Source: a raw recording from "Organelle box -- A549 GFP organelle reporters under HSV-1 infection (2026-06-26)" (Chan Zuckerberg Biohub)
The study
Live A549 human lung adenocarcinoma cells, each well carrying one GFP-tagged marker, are left uninfected or given mCherry-tagged herpes simplex virus 1 (HSV-1) at MOI 3 and imaged by spinning-disk confocal.

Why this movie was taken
It is one of 32 infected fields (wells B4, C4) filmed with GFP-tagged ACTB, alongside 9 uninfected fields (well A4); it was not chosen for what it shows. Top left: GFP-ACTB, a marker for the actin cytoskeleton, as a maximum projection that may not span the cells' whole depth. Top right: label-free phase reconstructed from brightfield. Bottom left: the virus's mCherry, which fills infected cells. Bottom right: Hoechst (DNA). The last three are single planes, so material out of that plane can be missed. There are 7 frames, at 0, 3, 6, 9, 12, 15 and 18 h after virus was added; cells can move, divide or detach unseen between them. Scale 0.352 µm per pixel. Fluorescence is shown with gamma 0.7 and fixed contrast, and the brightest parts can saturate. Bleaching, drift and focus are not corrected. Fields of one well may overlap and are not independent replicates.

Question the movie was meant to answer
What, if anything, changes in GFP-ACTB, cell shape, viral mCherry and DNA staining over 18 h after HSV-1 is added, and when?

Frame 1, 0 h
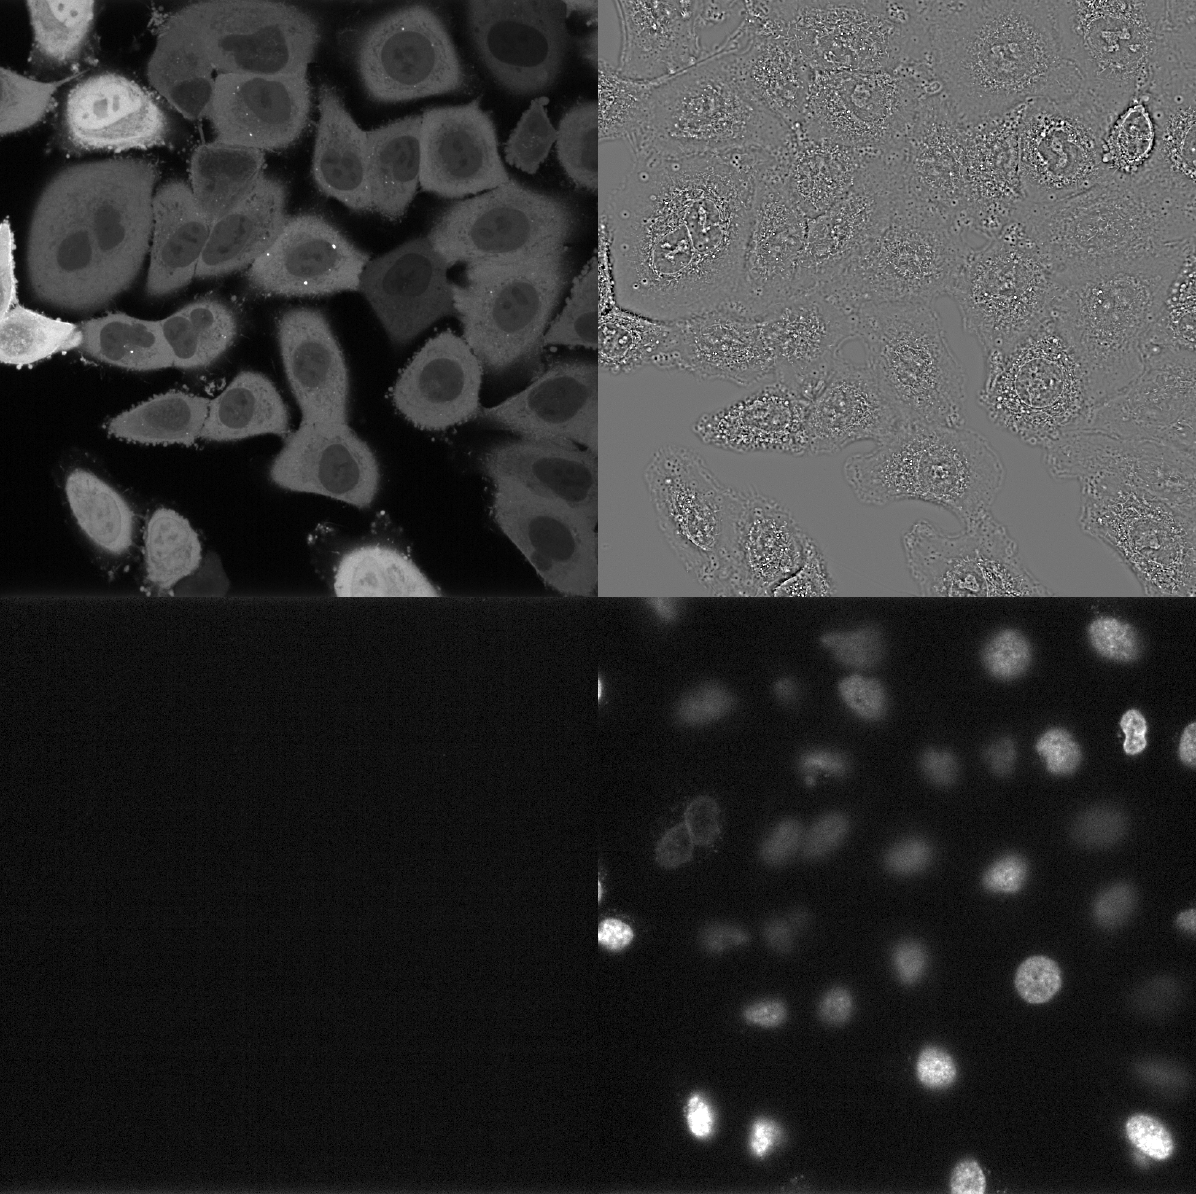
These A549 lung epithelial cells are spread and attached, with no sign yet of viral gene expression. Actin normally cycles between soluble monomers and filaments that brace the cortex, push out the edge and tension cell contacts. GFP-ACTB reports both pools, and here most of it is diffuse in the cytoplasm and weaker in the nucleus, so much of the tagged actin is probably unpolymerised. Filaments show mainly as fine spikes and bright dots along cell margins; stress fibres are not resolved. A few cells express far more reporter and fill the nucleus too, so brightness here reflects expression level as well as actin organisation.

Cells form a loose sheet with open gaps, their flat margins and granular cytoplasm clear in phase. Hoechst shows mostly oval interphase nuclei, at least one cell with two; the faint, blurred ones probably lie outside the plane.

HSV-1 is known to deliver its DNA into the nucleus, express genes in a cascade, replicate there, push chromatin aside and often round up its host. At MOI 3 most cells should receive virus, if the titre holds. The absence of mCherry means only that the reporter has not accumulated detectably; entry itself is invisible here. This is the baseline for later changes.

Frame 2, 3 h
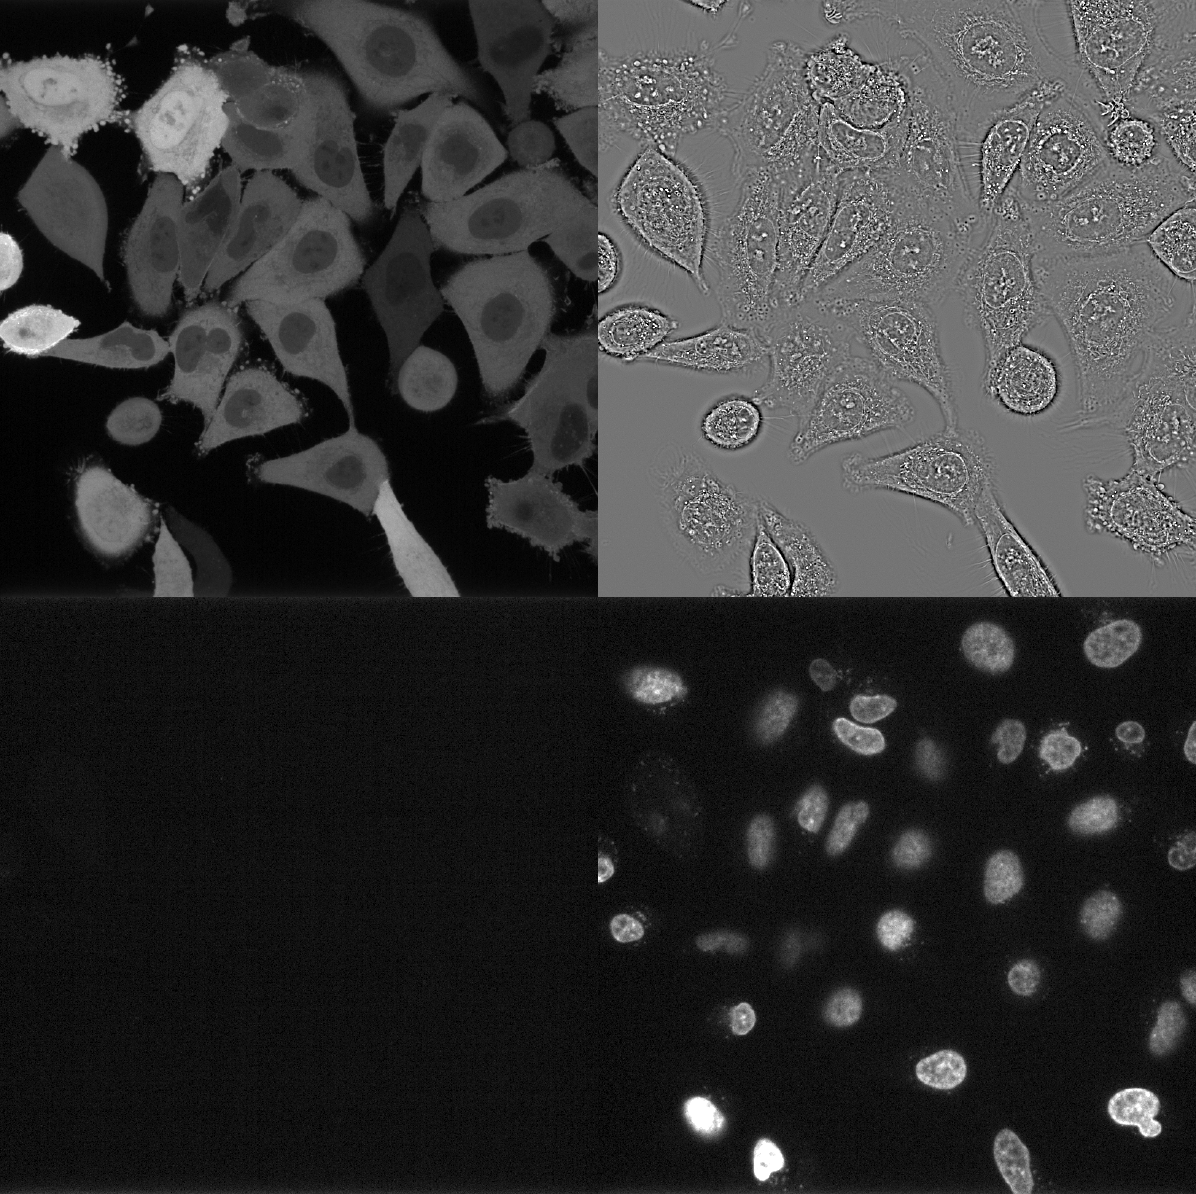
Some cells are pulling in and loosening their hold on the substrate as the first trace of viral mCherry appears. A spread cell near the middle of the field and the left member of a touching pair have become round. The broad binucleate cell has narrowed to a lemon shape, and it now carries mCherry just above background, as does its neighbour at the field edge. Several other cells are narrow or tapered, leaving wider gaps and fine actin spikes that are probably retraction fibres or filopodia. Actin has therefore been rearranged at the cortex and adhesions, while most GFP-ACTB stays diffuse and outside the nucleus. Many cells remain spread, so the response is uneven.

The two rounded cells have compact nuclei without condensed chromosomes, which argues against mitosis. Several nuclei show a sharper Hoechst rim, and some have small dots around them; a focal shift could explain much of this, and the dots could be dye in the cytoplasm.

HSV-1 immediate-early and early proteins can be made by 3 h, so infection may be driving the retraction. Cell cover here slips from 64 to 58% of the field, whereas in three uninfected fields imaged alike it rises from 38–39 to 45–48%, so imaging alone is an unlikely cause. Virus addition and well differences could still contribute.

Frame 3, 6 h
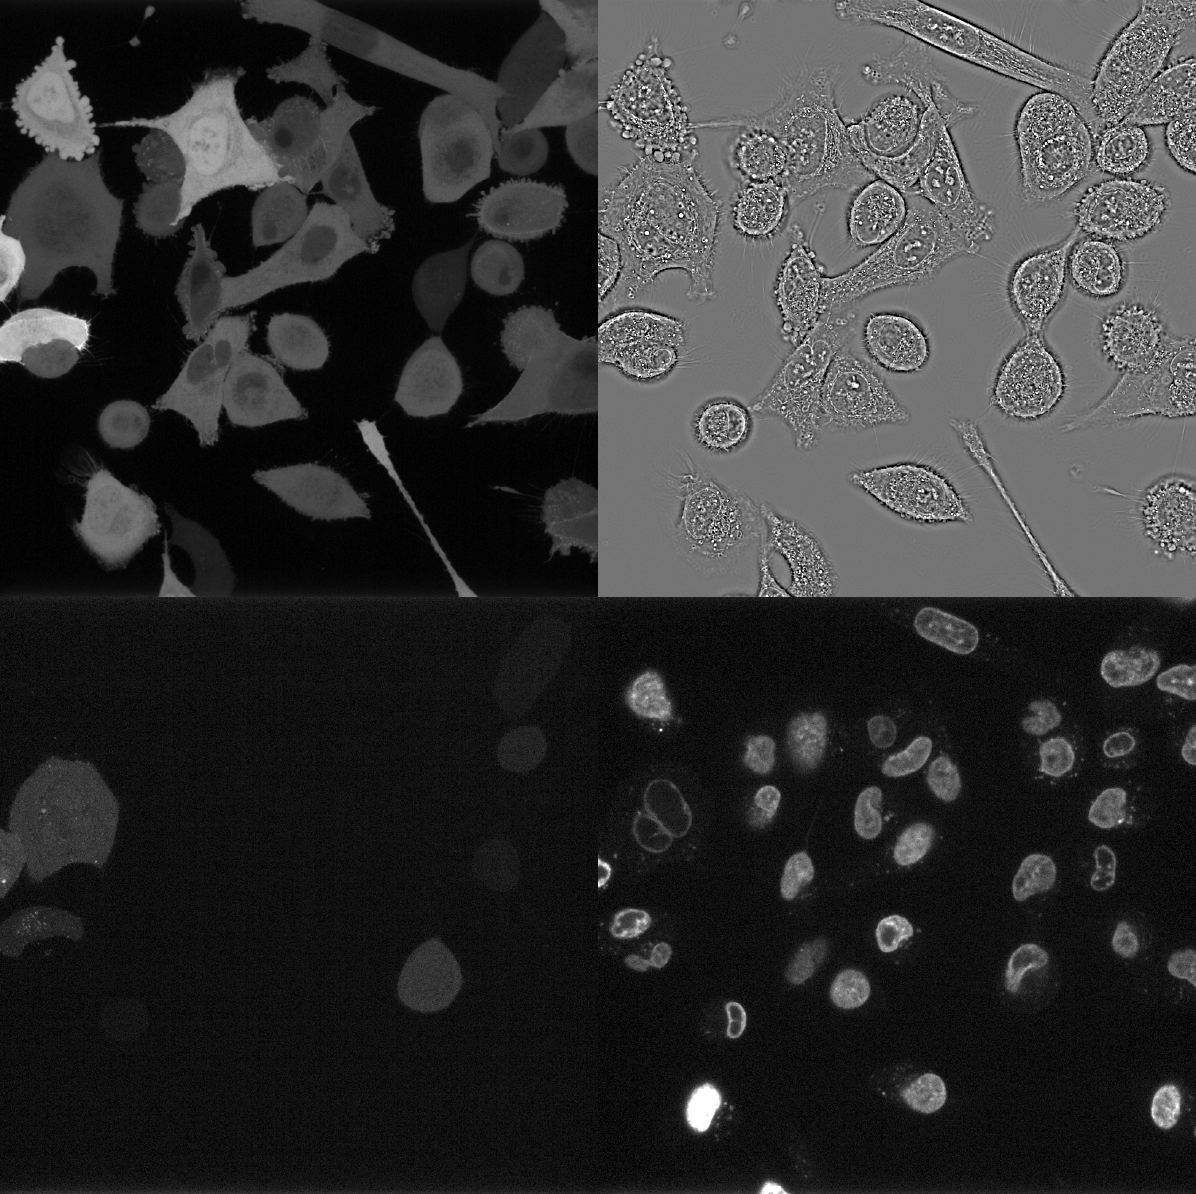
Viral gene expression is now plain: mCherry fills several cells, most strongly a broad binucleate cell at the edge of the sheet and the teardrop cell that was round at 3 h. Many mCherry-positive nuclei, including the faint ones, have hollowed, with Hoechst pushed into a rim or crescent. In the binucleate cell the nuclear centres have lost Hoechst while the rims brightened, so this is more than sharper focus. HSV-1 replication compartments displace chromatin this way [PMC6832731], so viral DNA replication has probably begun.

Three cells that were round at 3 h are now mCherry-positive, though one was already compact at 0 h. Rounding need not be permanent: the binucleate cell, narrowed at 3 h, has re-spread while its mCherry climbed steeply.

Contraction has meanwhile broken the sheet into rounded or spindle cells, and one strong GFP-ACTB expresser has thinned to a strand. Cell cover has fallen to about 42% of the field, while uninfected fields have risen to 57–61%, so the loss of spreading goes with the infected wells and not with imaging alone. Edges carry spikes and knobs, probably retraction fibres and blebs, while most GFP-ACTB stays diffuse. Many retracted cells still lack mCherry, perhaps because the reporter lags or because other stress contributes.

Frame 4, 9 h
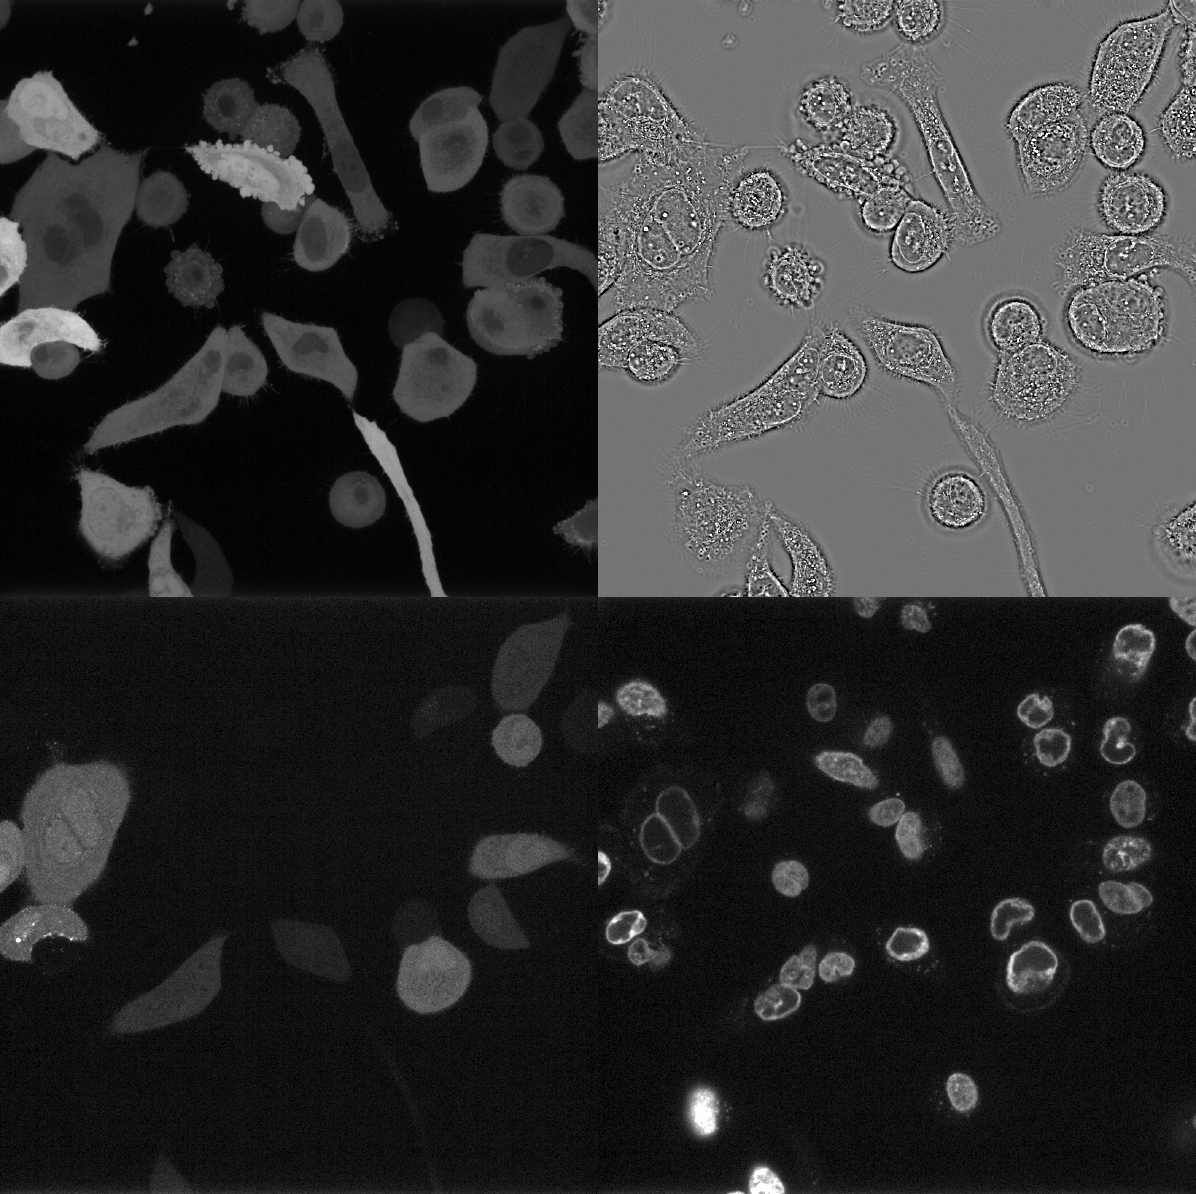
Viral gene expression is both rising and spreading through the population. mCherry has brightened in the binucleate cell and the former teardrop, and now also appears in spindle-shaped and angular cells. This staggered onset fits infections progressing at different rates. The binucleate cell's nuclei have expanded by about a tenth into thin-rimmed Hoechst shells that exclude GFP-ACTB more clearly and hold about 1.2 times the cytoplasm's mCherry, as expected if growing replication compartments displace chromatin. Hollow or rimmed nuclei are now common elsewhere too.

The spindle may already be a product of cell fusion. At 6 h its place held a cell with a two-lobed nucleus and no mCherry, next to a round mCherry-positive cell with a hollow nucleus. The round cell is gone, and one smooth outline now encloses the two-lobed nucleus and a rimmed one, with even mCherry from end to end. Tight stacking of two cells, or detachment of the round one, cannot be excluded.

Actin-driven shape change still does not track mCherry. The binucleate cell remains spread, whereas a star-shaped strong GFP-ACTB expresser has contracted into a blebbing spindle without detectable mCherry. Blebs form when pressure pushes membrane off a weakened or contracting cortex. They can be reversed: what appears to be the blebbing cell near the binucleate one is now smooth, so blebbing here need not mean death. Most GFP-ACTB remains diffuse.

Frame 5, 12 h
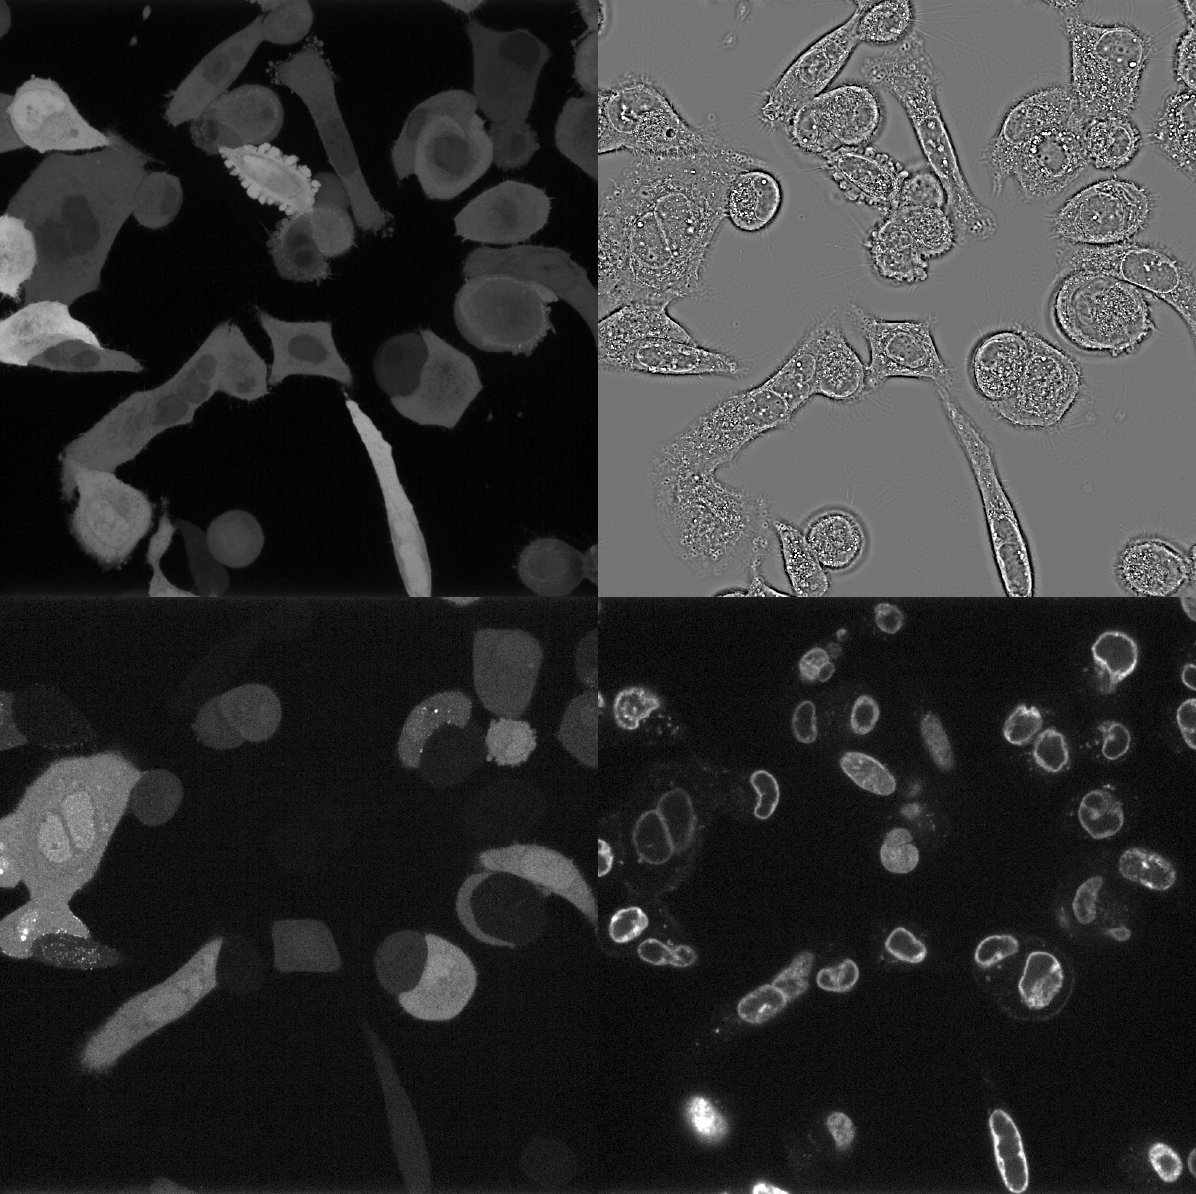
Infection is still spreading and maturing, but actin has not collapsed. mCherry rises strongly in the two-nucleus spindle and in the binucleate cell, whose nuclei now hold about 1.3 times the cytoplasm's level. It also reaches rounded cells that lacked clear signal at 9 h. The thin, strong GFP-ACTB expresser is now clearly mCherry-positive around a long, hollow nucleus, as expected if replication compartments have pushed chromatin to the rim.

Some infected cells can still remodel their cortex and adhesions: the angular cell has spread into a four-cornered shape, and the spindle's small round neighbour has flattened against it. The blebbing strong expresser keeps contracting without clear mCherry and with DNA across its nucleus, so blebbing remains a poor proxy for infection stage.

Several cells now press deeply together. mCherry-positive crescents curve around dimmer round cells, which suggests indentation or partial wrapping; engulfment is possible, but a single plane cannot prove it. A sharp mCherry step divides each pair, so their cytoplasms have not mixed. No general stress-fibre build-up or loss of diffuse GFP-ACTB is evident.

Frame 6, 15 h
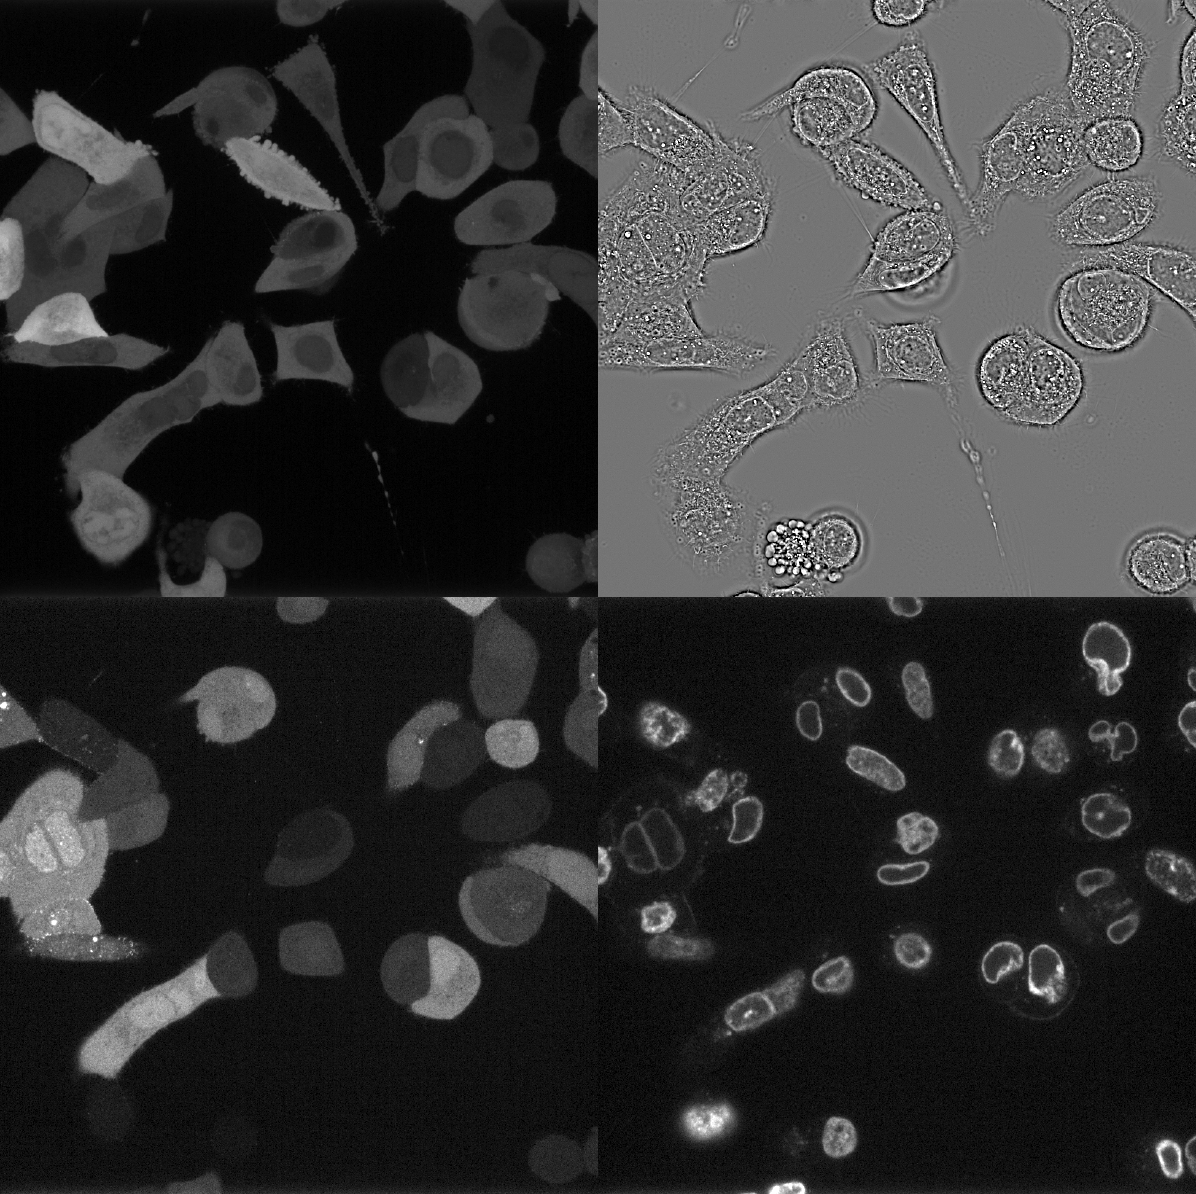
Infection keeps advancing, and the first likely death appears. A dim GFP-ACTB cell at the sheet's lower edge has broken into a cluster of dim blebs with only a faint Hoechst trace in this plane. It lacked clear mCherry at 12 h, so death from infection is unproven. The thin strong expresser has left the field or detached, leaving a beaded strand, probably a retraction fibre.

mCherry now shows weakly in more cells and has strengthened in established ones. The small blebbing mCherry-positive cell has smoothed while its nucleus became lobed. The strong expresser, with at most a trace of mCherry, has re-elongated and its blebs have shrunk. Both retain a working cortex.

Two mCherry-positive cells have probably fused. At 12 h a clear step in mCherry and GFP-ACTB divided them; now the mCherry step is gone, and one rounded outline holds two hollow nuclei. HSV-1 glycoproteins can fuse cells, but phase still outlines an inner round body, so engulfment or stacking is not excluded. In the large round pair the dim inner cell has risen several-fold toward its bright crescent, yet the step remains. Sharp mCherry steps persist across other contacts too, arguing against widespread fusion.

